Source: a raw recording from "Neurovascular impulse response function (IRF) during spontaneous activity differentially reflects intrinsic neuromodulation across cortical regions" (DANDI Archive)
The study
The authors image the dorsal cortex of awake, head-fixed mice with a wide-field microscope during spontaneous activity, recording neuronal calcium, a neuromodulator (norepinephrine or acetylcholine) and hemoglobin together, with pupil, whisking and body movement.

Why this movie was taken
It is one of many resting-state runs, not chosen for its content, and may be uneventful. Female Thy1-jRGECO1a mouse Thy1_152, acetylcholine sensor, no stimulus. One of two imaged hemispheres, front up, midline at left (picture may be rotated or mirrored). Panels, left to right, brighter meaning more: calcium (jRGECO1a dF/F, -3.2 to +10.7%); acetylcholine (GRAB-ACh dF/F, -0.8 to +7.0%); total hemoglobin change (blood volume, -4.9 to +5.2 uM); deoxyhemoglobin change (-6.3 to +4.6 uM). 188 frames, 0 to 37.4 s, about 0.2 s apart, two original frames averaged in each; smoothed, black outside the brain mask; single cells not resolved; spatial scale not recorded. Vessel outlines or dimming in panels 1-2 can be artefacts. Pupil (fraction of eye diameter, run median 0.54): 0.60-0.64 until 15 s, 0.42 at 15-16.5 s, 0.58 next, then 0.62-0.67. Whisking (run median 0.11, maximum 1.00): 0.07-0.22, highest at 15-16.5 s and 19.5-21 s.

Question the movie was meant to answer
How do calcium, acetylcholine and hemoglobin vary over time and across cortical regions, and does their relationship depend on arousal?

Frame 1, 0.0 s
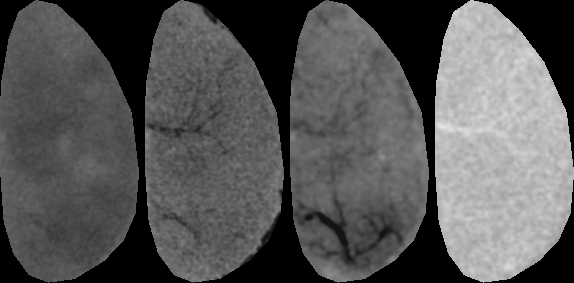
The dorsal cortex of an awake mouse couples excitatory neurons, cholinergic input and blood supply. Thy1-driven jRGECO1a reports pooled calcium, mostly from pyramidal neurons and their processes, and GRAB-ACh reports acetylcholine, supplied mainly by basal forebrain axons. Active neurons consume oxygen; in other work, neurons, interneurons and astrocytes signal arterioles to dilate about a second later, so blood volume rises and inflowing oxygenated blood washes out deoxyhemoglobin. Acetylcholine rises with arousal and can change both firing and vessel tone. The recording asks how these signals covary across regions, and whether arousal alters that relationship.

At present the neurons are fairly quiet: calcium sits near baseline, with only faint patches of higher activity in the middle and lateral cortex. Acetylcholine is moderately above baseline and fairly uniform, which fits a pupil wider than the run median; the dark branching lines there probably reflect vessel absorption. Tissue blood volume is about 2 uM below baseline, and far lower in a branching posterior surface vessel that is probably narrowed or drained. This could be an artery, because deoxyhemoglobin shows no matching drop, or a vessel of the overlying meninges. Deoxyhemoglobin is raised across the hemisphere, and more so along a probable vein running to the midline, suggesting that oxygen delivery is currently low relative to use. One frame cannot show what led to this.

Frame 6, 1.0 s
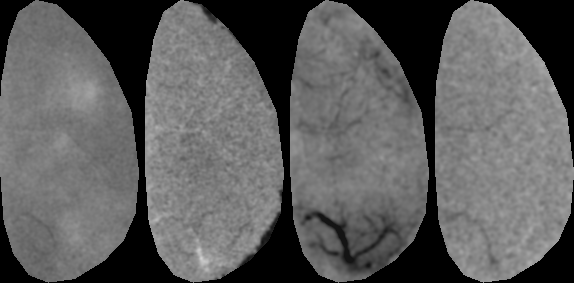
Fresh oxygenated blood is now reaching the cortex faster than the tissue uses it. Tissue blood volume rises by about 1 uM within 0.6 s, and deoxyhemoglobin falls across the whole hemisphere, mostly after 0.4 s, so added inflow, probably with faster flow, drives the washout. The posterior vessel stays low and barely shares the rise. The probable midline-draining vein swings further, from above the surrounding tissue to slightly below it, as expected where venous blood is concentrated.

Neuronal activity is more local and quicker. Medial and posterior calcium dips at about 0.6 s, while anterolateral cortex, probably sensorimotor, becomes active and forms a clear focus at 0.8-1.0 s; calcium elsewhere then recovers. This focus appears after blood volume and deoxyhemoglobin began changing, so it cannot have started the washout; earlier activity or a systemic change may have.

GRAB-ACh dips briefly, then rises broadly by 1.0 s, while the pupil stays wide. Acetylcholine release is plausible, but the vein reverses contrast in step with deoxyhemoglobin, so residual blood absorption may contribute.

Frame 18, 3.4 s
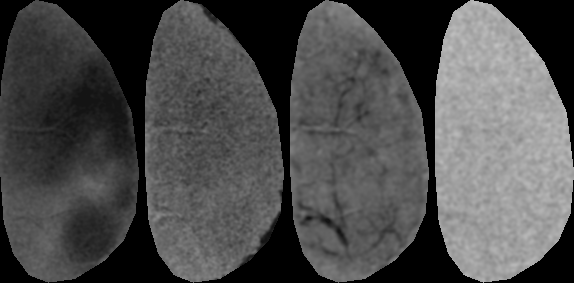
Cortical excitatory neurons swing from patchy activity into a deep, regional lull. Anterolateral calcium fades, returns more strongly at 1.8 s while probable visual cortex dips, and is followed by broader activity at 2.2 s. Calcium then falls, first centrally, leaving anterior and lateral cortex and a round posterior area low by 3.4 s, with a more active patch between them. These fast, regional swings suggest synchronized up and down states in local networks, although the pupil stays wide.

The washout ends after about 1.8 s: deoxyhemoglobin climbs almost uniformly and the midline-draining vein loses its dark contrast. Because calcium falls unevenly during this rise, weakening oxygen delivery is more likely than new neuronal demand, perhaps from a systemic or widespread vascular oscillation. The posterior vessel is nevertheless refilling, probably by relaxing, while tissue volume drops slightly.

GRAB-ACh peaks near 1.8 s, then declines broadly. Cholinergic release may be easing, but the opposing deoxyhemoglobin rise leaves absorption as an alternative.

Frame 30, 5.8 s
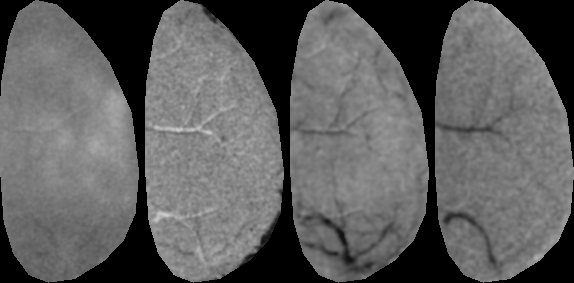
Oxygen supply falls behind demand, then recovers abruptly. Deoxyhemoglobin peaks across the hemisphere at about 4.2-4.6 s, then drops below baseline by 5.4-5.8 s. At 5.0 s the draining veins remain rich in deoxyhemoglobin while tissue is clearing, as expected if venous outflow lags tissue; by 5.8 s they too are low. Tissue blood volume climbs about 3 uM between 4.4 and 5.2 s, just ahead of the clearance, then slips back by 5.6 s, so a brief pulse of added inflow, probably from vessel dilation, contributes to this second washout. Its recurrence within several seconds and its uniformity favour a widespread vascular or systemic oscillation.

Pyramidal networks do not follow this common rhythm. Calcium recovers first posteriorly and medially, then in lateral, probably somatosensory, cortex at 4.6 s; medial and posterior areas dip again before broad recovery at 5.8 s.

GRAB-ACh falls and rebounds opposite to deoxyhemoglobin, with matching vein reversals while the pupil stays wide, making blood absorption a stronger explanation than cholinergic release. The posterior deoxyhemoglobin swing follows a separate curved vein rather than the branching tree that loses volume, so the two are different vessels lying close together.

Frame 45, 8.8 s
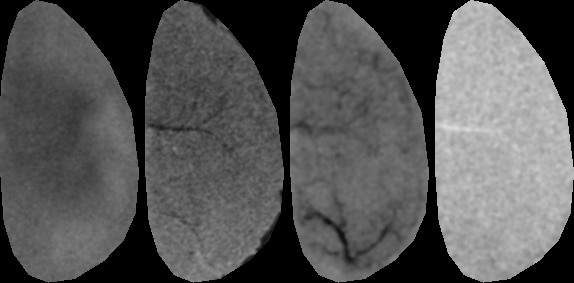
The cortex is losing its oxygen surplus again. Deoxyhemoglobin stays low until about 7.2 s, edges up by 7.8 s, then climbs steeply and almost uniformly between 8.2 and 8.6 s. The midline-draining vein follows nearly in step but swings about 1.7 times as far, passing from below to above tissue between 8.4 and 8.6 s. Blood volume falls first, from a high around 6.4 s to a low near 8.4 s, so vessel constriction or a pressure fall probably reduces inflow. High-deoxyhemoglobin phases now recur roughly every 4 s, faster than the classic 0.1 Hz vasomotion described elsewhere; the driver remains unknown.

Pyramidal networks switch regionally and faster. Lateral, probably somatosensory, cortex stays active at 6.8 and 7.8 s while most other areas are quiet; medial and posterior cortex rebounds at 8.4 s as part of lateral cortex drops, a posterior focus follows at 8.6 s, then medial-central cortex falls quiet by 8.8 s.

GRAB-ACh again falls opposite to deoxyhemoglobin with the pupil wide, consistent with absorption. Posterior cortex is the exception: its signal barely falls although deoxyhemoglobin rises there too, and its neurons have just been active, so some local cholinergic release is possible.

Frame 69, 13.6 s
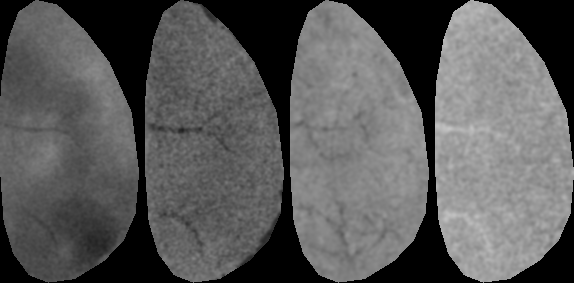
Short bursts of pyramidal activity now precede pulses of blood inflow. Calcium leaves a deep anterior-central lull at 9.6 s for a broad burst at 10.2 s, leaving medial and anterolateral foci at 10.4 s. Blood volume then jumps by nearly 3 uM, peaking at 11.0-11.4 s. A lateral, probably somatosensory, focus stands out at 12.0 s, and medial-central cortex fires its strongest burst so far at 13.2 s, with blood volume rising again through 13.6 s. The delay of about a second fits neurovascular coupling, but both inflows are almost hemisphere-wide, so a systemic pulse could contribute. By 13.6 s probable visual cortex is quiet.

Oxygen balance follows the inflow. Deoxyhemoglobin eases by 9.6 s, peaks at 10.4 s, clears by 11.2 s, rebuilds to another peak near 13.2 s and falls again, so the spacing is irregular. The midline-draining vein is still rich in deoxyhemoglobin at 10.8-11.0 s while tissue is clearing, a brief venous lag, and falls below tissue by 11.2 s.

GRAB-ACh mostly mirrors deoxyhemoglobin and rebounds at 11.4-11.6 s, shortly after the clearance. At 13.2 s, however, medial GRAB-ACh more than doubles with the burst while deoxyhemoglobin stays high, which absorption cannot explain; brief acetylcholine release is plausible.

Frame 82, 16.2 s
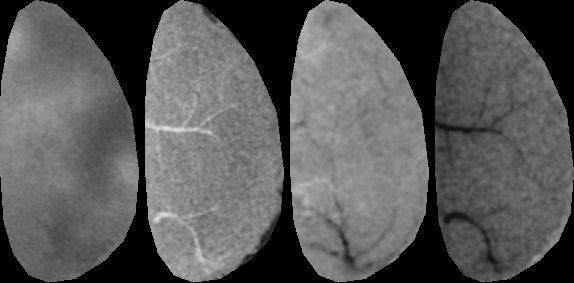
Pyramidal networks fall into a wide lull, then reactivate, and a strong oxygen surplus follows. At 14.0 s calcium is low almost everywhere except a lateral patch, deepest in probable visual cortex, which stays silent through 14.4 s. Broad recovery with an anterolateral focus comes at 14.8 s; by 16.2 s activity favours central cortex and the anterior midline edge.

Deoxyhemoglobin reaches a low at 14.4 s, about half a second after blood volume peaked at 13.8 s, as expected if washout trails inflow. It then jumps by 14.8 s, the posterior vein following within about 0.2 s, and clears deeply by 16.2 s. Blood volume bottoms at 14.6-14.8 s, when an anterior branching vessel, probably an artery because deoxyhemoglobin does not outline it, looks constricted. Volume then refills by 15.8 s, about a second after the calcium rebound, so neurovascular coupling may contribute, although the washout is much more uniform.

GRAB-ACh rises after 15.4 s alongside increased whisking (15-16.5 s), as expected from cholinergic arousal, but it mirrors deoxyhemoglobin even in veins, so release remains unproven. Whisking with a smaller pupil is unusual for arousal; a blink or tracking error is possible.

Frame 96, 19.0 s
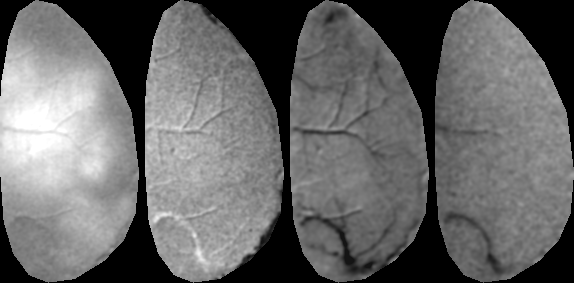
Pyramidal networks build up in steps to the strongest, widest burst so far. Medial-central calcium stays raised, reaching 7% with small anterolateral and posterolateral foci at 17.2-17.4 s, dips at 17.8 s and recovers from 18.0 s. From this plateau it surges within 0.4 s of 18.6 s across medial-central cortex and into a lateral, probably somatosensory, focus. The anterior pole and probable medial visual cortex are largely spared. Whisking has been raised since 15 s, so a sensorimotor network engaged by small movements is likely, though whisking averages are too coarse to time this onset and a spontaneous up state remains possible.

Oxygen surplus is deepest near 16.6 s, then shrinks: deoxyhemoglobin climbs broadly after 17.2 s, in veins as well as tissue, but is still below baseline at 19.0 s. Blood volume declines overall by 19.0 s. The posterior tree empties abruptly at 18.8 s as the burst begins, too early for hyperemia; a pressure or movement-related vascular response could do this. Paired edges along vessels suggest slight brain motion, which could exaggerate it.

Medial GRAB-ACh rises with the surge, from 3.6% to between 4 and 5%, although deoxyhemoglobin hardly changes up to 19.0 s. Some acetylcholine release is therefore plausible, with optical crosstalk from the calcium sensor an alternative.

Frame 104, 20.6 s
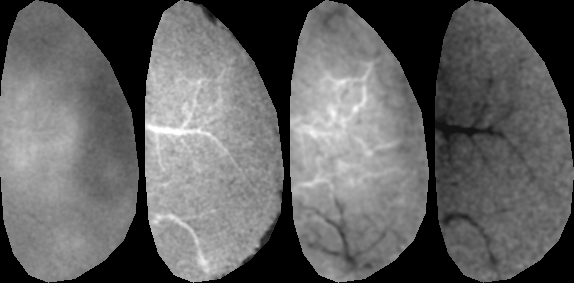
Functional hyperemia now probably follows the burst, and for the first time the blood response clearly matches a neuronal pattern in space. Pyramidal activity stays strong through 20.2 s while its focus shifts, from lateral, probably somatosensory, cortex at 19.2 s to central cortex at 19.6 s and its anterolateral border at 19.8-20.0 s. It then fades quickly, returning lateral cortex towards baseline and leaving central cortex at about half its peak by 20.6 s. The overlap with the highest whisking of this recording fits sensorimotor engagement.

Blood volume rises from 19.4-19.6 s, within about a second of the surge, mostly over the active central cortex. Branching anterior vessels fill without matching deoxyhemoglobin, which supports arterial dilation. Deoxyhemoglobin falls first near the medial active zone, then broadly; the midline-draining vein clears deeply only at 20.4-20.6 s, as oxygenated blood reaches outflow. The posterior tree stays largely emptied while cortical arteries swell, so it may be a meningeal or draining vessel giving up space; in other work such vessels lose blood at movement onset before cortex fills [PMC11931294].

Medial GRAB-ACh climbs from about 4 to 5.6% by 20.2 s. The vein brightens as its deoxyhemoglobin drops, so reduced absorption explains part of this; the rest tracks calcium, and release remains possible.

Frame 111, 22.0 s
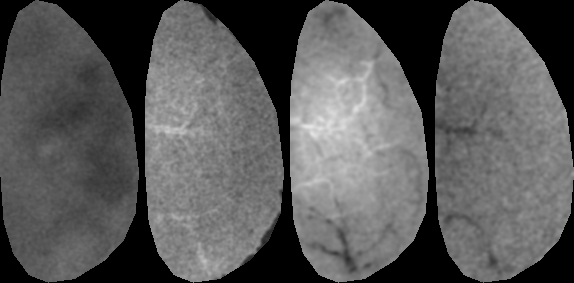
Pyramidal networks reignite rather than wind down: the fade at 20.6 s was only a pause. Calcium surges across medial-central cortex within 0.4 s and peaks at 21.0 s, as intense there as the bursts at 19.0 and 20.2 s but covering less cortex, with a sharp lateral border that suggests one connected sensorimotor territory. Lateral cortex joins only weakly at 21.2 s. The whole hemisphere then falls into a lull by 22.0 s, with part of the former active zone among the lowest areas. This looks like an up state followed by a down state; waning excitation or inhibition could end it, and the high-whisking period ends at about the same time.

Blood volume eases around 21.2 s, then rises over medial-central tissue at 21.8-22.0 s, about a second after peak firing, supporting functional hyperemia, although it stays below the first filling. Deoxyhemoglobin nevertheless climbs broadly to 21.4-21.8 s, including outside the active zone, so higher local oxygen use cannot explain all of it. By 22.0 s it is falling again medially, consistent with new inflow.

Medial GRAB-ACh stays high through 21.2 s although deoxyhemoglobin is already rising, then falls from about 5 to 3% by 22.0 s with little further deoxyhemoglobin change. It follows calcium here, so an acetylcholine decline is plausible despite the wide pupil.

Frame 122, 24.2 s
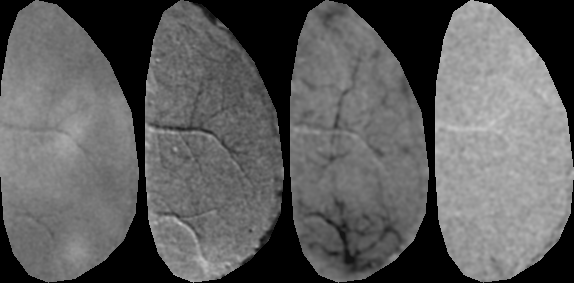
The hyperemia collapses and the oxygen surplus is lost while pyramidal networks recover. The down state deepens at 22.4 s, lowest in anterolateral and lateral, probably sensorimotor, cortex. Recovery is regional: a posterior focus at 23.2 s, anterior and lateral areas at 23.4 s while medial-central cortex stays low, then medial-central cortex by 23.8 s and a central focus at 24.2 s.

Blood volume holds until 22.4 s, then falls steadily. The anterior branching vessels lose their fullness and appear emptied by 23.2 s without matching deoxyhemoglobin, so arteries are probably constricting as the burst's dilating drive fades; the fall starts about a second after calcium collapsed. The posterior vessels empty too, outside the burst's territory, so a systemic or widespread vascular component is likely. Deoxyhemoglobin stays low until about 22.8 s, then returns to baseline hemisphere-wide by 23.2 s, before calcium recovers broadly, again favouring reduced supply. The midline-draining vein exceeds tissue from about 23.4 s, and the posterior vein loses its surplus in the same interval.

GRAB-ACh had already dropped with calcium by 22.6 s while deoxyhemoglobin was steady, so falling acetylcholine is plausible; its later fall with the deoxyhemoglobin rise is consistent with absorption. Paired vessel edges at 24.2 s suggest brain motion.

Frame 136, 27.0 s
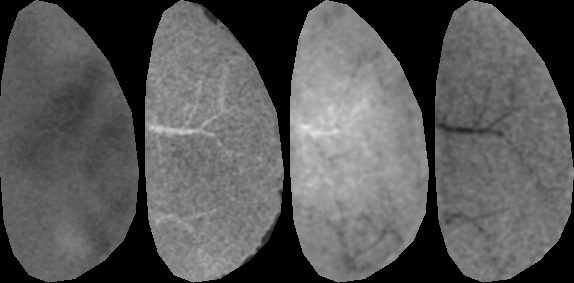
Pyramidal networks run through another down-up-down cycle, and local functional hyperemia probably follows. At 24.6 s calcium drops broadly, lowest in probable visual and medial cortex, while a lateral, probably somatosensory, patch persists. Medial-central cortex reignites at 25.6 s and by 25.8-26.0 s adds anterolateral and lateral foci. It fades by 26.6 s and falls into a broad lull at 27.0 s. This burst is shorter and weaker than those near 20 s, and whisking is only slightly raised around it, so strong movement is not required.

Blood volume stays low through 26.0 s, then jumps by 26.6 s over the medial-central territory while posterior vessels lag. The delay of about a second from calcium onset and the shared territory support neurovascular coupling. The posterior tree again empties at 25.8 s as the burst develops, though brain motion is visible then. Deoxyhemoglobin falls at 25.0-25.2 s before volume rises, rebounds uniformly at 26.0 s, then clears; the midline-draining vein is deeply cleared at 27.0 s. Faster flow probably caused the first washout.

GRAB-ACh stays low centrally at 25.2 s, where calcium is low but deoxyhemoglobin is nearly uniform, so a local cholinergic dip is plausible. It then rises to about 3.4% with the burst at 25.6-26.2 s, although deoxyhemoglobin is steady and then rises, which should darken it; brief acetylcholine release fits better than absorption.

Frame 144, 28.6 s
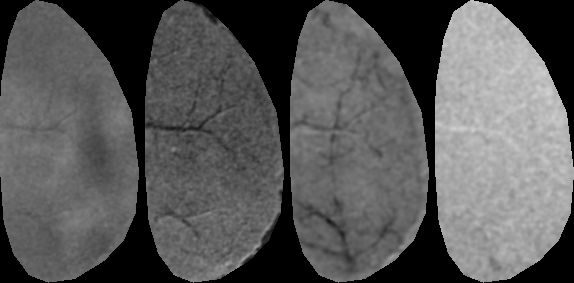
The hyperemia collapses within about 0.4 s, and the cortex slides from oxygen surplus to a mild deficit. Blood volume is still high centrally at 27.2 s, but by 27.6 s anterior and posterior surface vessels have lost volume, reaching a low near 28.0-28.4 s. Most posterior branches have no deoxyhemoglobin counterpart, so the tree is not simply the curved vein beside it; it could be arterial or meningeal. Loss of neuronal drive during the preceding lull could contribute centrally, but the reach of the vessel change favours widespread constriction or a pressure fall.

Deoxyhemoglobin climbs across tissue from 27.6 s and passes baseline by 28.6 s. The midline-draining vein climbs with it but through a larger range, so its contrast reverses between 28.0 and 28.6 s mainly because venous blood amplifies the tissue change, with at most a fraction of a second of delay.

Pyramidal networks partly recover at 27.6 s, dip medially at 27.8-28.0 s, then reactivate centrally by 28.4 s as lateral, probably somatosensory, cortex falls quiet.

GRAB-ACh and its vein contrast reverse with deoxyhemoglobin. Tissue GRAB-ACh falls most where deoxyhemoglobin rises most, which fits absorption and gives no separate sign of cholinergic decline.

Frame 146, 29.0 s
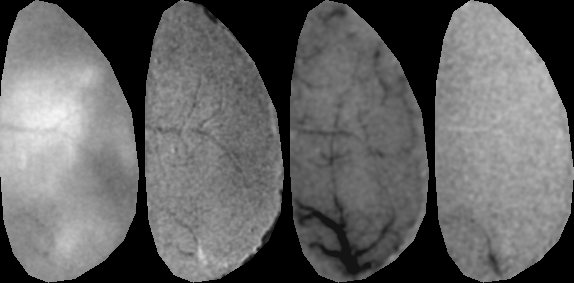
Pyramidal networks fire another abrupt burst in the medial-central territory. Calcium jumps within 0.2 s and strengthens by 29.0 s, adding small anterolateral and posterior foci, while lateral, probably somatosensory, cortex stays quieter beyond the familiar sharp border. Whisking, low just before, rises again in this period (28.5-30 s), so the repeated footprint fits a connected network that engages when the animal moves its whiskers.

The vasculature changes too soon and too widely to be hyperemia from this burst. By 28.8 s the posterior tree loses volume sharply and its trunk also loses deoxyhemoglobin, while tissue volume slips by 29.0 s. Emptying this fast is hard to explain by smooth-muscle constriction alone. In other work, draining and meningeal veins lose blood at movement onset, before cortical vessels fill, perhaps making space inside the skull [PMC11931294]; the same may happen here, although brain motion could exaggerate it. Deoxyhemoglobin falls almost uniformly, so less blood, and perhaps faster flow, may contribute. The midline-draining vein still slightly exceeds tissue.

Medial GRAB-ACh more than doubles, from 1.2 to about 2.9%, within the same 0.2 s. The deoxyhemoglobin fall is under 1 uM, too small to explain this, and jRGECO1a leakage into a GRAB channel is reported as only 3-9% in a similar system [PMC11177117]. Rapid acetylcholine release is therefore likely, though unproven.

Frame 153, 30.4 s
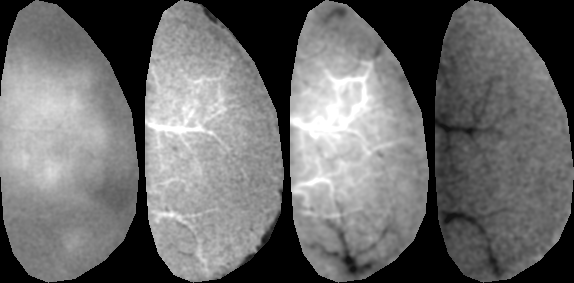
Functional hyperemia now follows the burst, with its clearest arterial response so far. Pyramidal networks keep medial-central cortex strongly active through 30.2 s while lateral cortex dips around 29.8 s; activity then begins to weaken, with a more posterior medial focus by 30.4 s. Blood volume begins rising at 29.4 s and visibly fills central branches by 29.6 s, less than a second after calcium onset. A looping anterior network swells through 30.4 s without matching deoxyhemoglobin, so these are probably arterioles relaxing in response to neuronal signals. The posterior tree only partly refills.

Oxygen delivery overtakes use after 29.6 s. Deoxyhemoglobin falls broadly by 30.0 s, then further in medial cortex; the midline-draining vein, rich in it at 29.4 s while tissue is near baseline, is deeply cleared by 30.4 s, a clear case of venous outflow trailing tissue.

GRAB-ACh is high from the start of this period: at 29.4 s medial tissue shows about 3.6%, three times its value at 28.6 s, with deoxyhemoglobin nearly the same. That early part favours acetylcholine release. It rises further to about 5% as deoxyhemoglobin clears, so reduced absorption adds to it. Its signal also brightens along the blood-filled anterior loop, where extra absorption should darken it, so overcorrection for hemoglobin may contribute in vessels.

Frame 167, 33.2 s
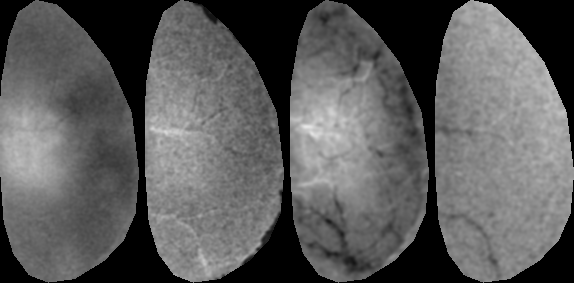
The hyperemia matures into a deep oxygen surplus while pyramidal networks keep firing, and then activity and supply collapse together. Blood volume peaks centrally at about 30.8 s. Deoxyhemoglobin falls furthest at 31.4 s, most strongly in medial and anterior-central cortex; this local washout about two seconds after the 29.0-29.6 s burst supports neurovascular coupling. Its clearance outlines the midline-draining vein and its branches but hardly overlaps the filled anterior loop, which remains probably arterial.

After a partial dip at 30.6 s, calcium climbs again from a medial focus, peaks across medial-central cortex at 31.8-32.0 s and reaches a posterior, probably visual, focus at 32.2 s. By 33.2 s only a medial patch persists. Whisking stays raised until about 33 s. This activity adds no second filling step; instead, volume holds its plateau until about 32.2 s, as expected if continuing drive keeps arterioles open. It then falls, first laterally where calcium has already dropped, and stays higher near the active patch. Deoxyhemoglobin rises hemisphere-wide after 32.4 s.

GRAB-ACh mirrors deoxyhemoglobin in the venous tree, but medial tissue peaks near 6% at 32.0 s and stays high through 32.6 s while deoxyhemoglobin is already rising. It follows calcium there, so sustained acetylcholine release is plausible.

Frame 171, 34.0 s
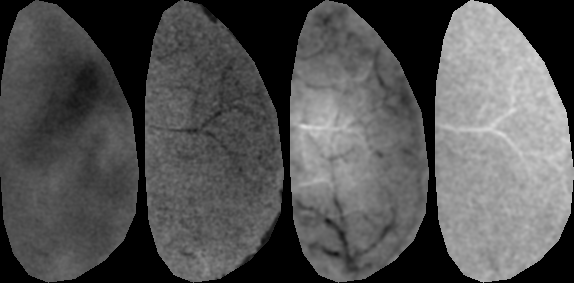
Pyramidal networks finish the medial burst and slide into a new regional down state while oxygen use outpaces supply. The medial patch fades by 33.6 s. A low-calcium focus in anterolateral, probably sensorimotor, cortex deepens and extends as an oblique band toward medial-central cortex by 34.0 s, suggesting that silence spreads through the territory that usually fires together. Probable visual cortex dips separately at 33.4 s, then partly recovers.

Deoxyhemoglobin climbs almost uniformly even as neurons quieten, again favouring weaker delivery over greater demand. Lateral branches of the midline-draining vein become rich in it before the medial trunk does, the clearest sign yet of deoxygenated blood moving downstream. Medial tissue and that trunk keep high blood volume, so lingering hyperemia now probably includes pooled venous blood; the posterior tree stays emptied.

GRAB-ACh falls broadly despite the wide pupil. Its vein darkens in the same branch-to-trunk order, strongly implicating blood absorption, though some cholinergic decline could be hidden beneath it.

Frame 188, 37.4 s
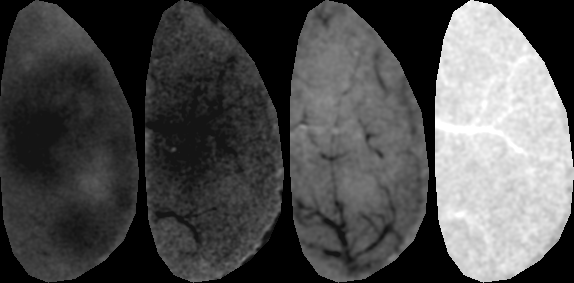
The clip ends in a deep oxygen deficit, close to that at 4.4 s, while its most active network falls silent. Pyramidal calcium stays low in the anterolateral band, then from 36.2 s the lull settles on medial-central cortex and is deepest at 37.4 s; probable visual cortex also dips, while a posterolateral patch stays more active. Whisking is at its lowest of the recording, so reduced movement or arousal may help silence this network, although the pupil stays wide.

The posterior tree refills partly by 35.2 s as the midline-draining vein clears, a brief relief. Surface vessels then lose volume hemisphere-wide by 36.2 s, and deoxyhemoglobin climbs steeply and almost uniformly. Falling demand cannot explain this; weaker neuronal drive to arterioles, constriction or a pressure fall probably cuts inflow. Rising deoxyhemoglobin outlines a separate curved posterior vein rather than the emptied tree, so the tree is probably arterial or meningeal rather than part of that vein.

GRAB-ACh sinks most in medial-central tissue, where deoxyhemoglobin is only slightly higher than elsewhere, and its map follows calcium beyond what hemoglobin explains. Absorption explains the dark veins, but a local acetylcholine decline alongside neuronal silence is plausible despite the wide pupil.

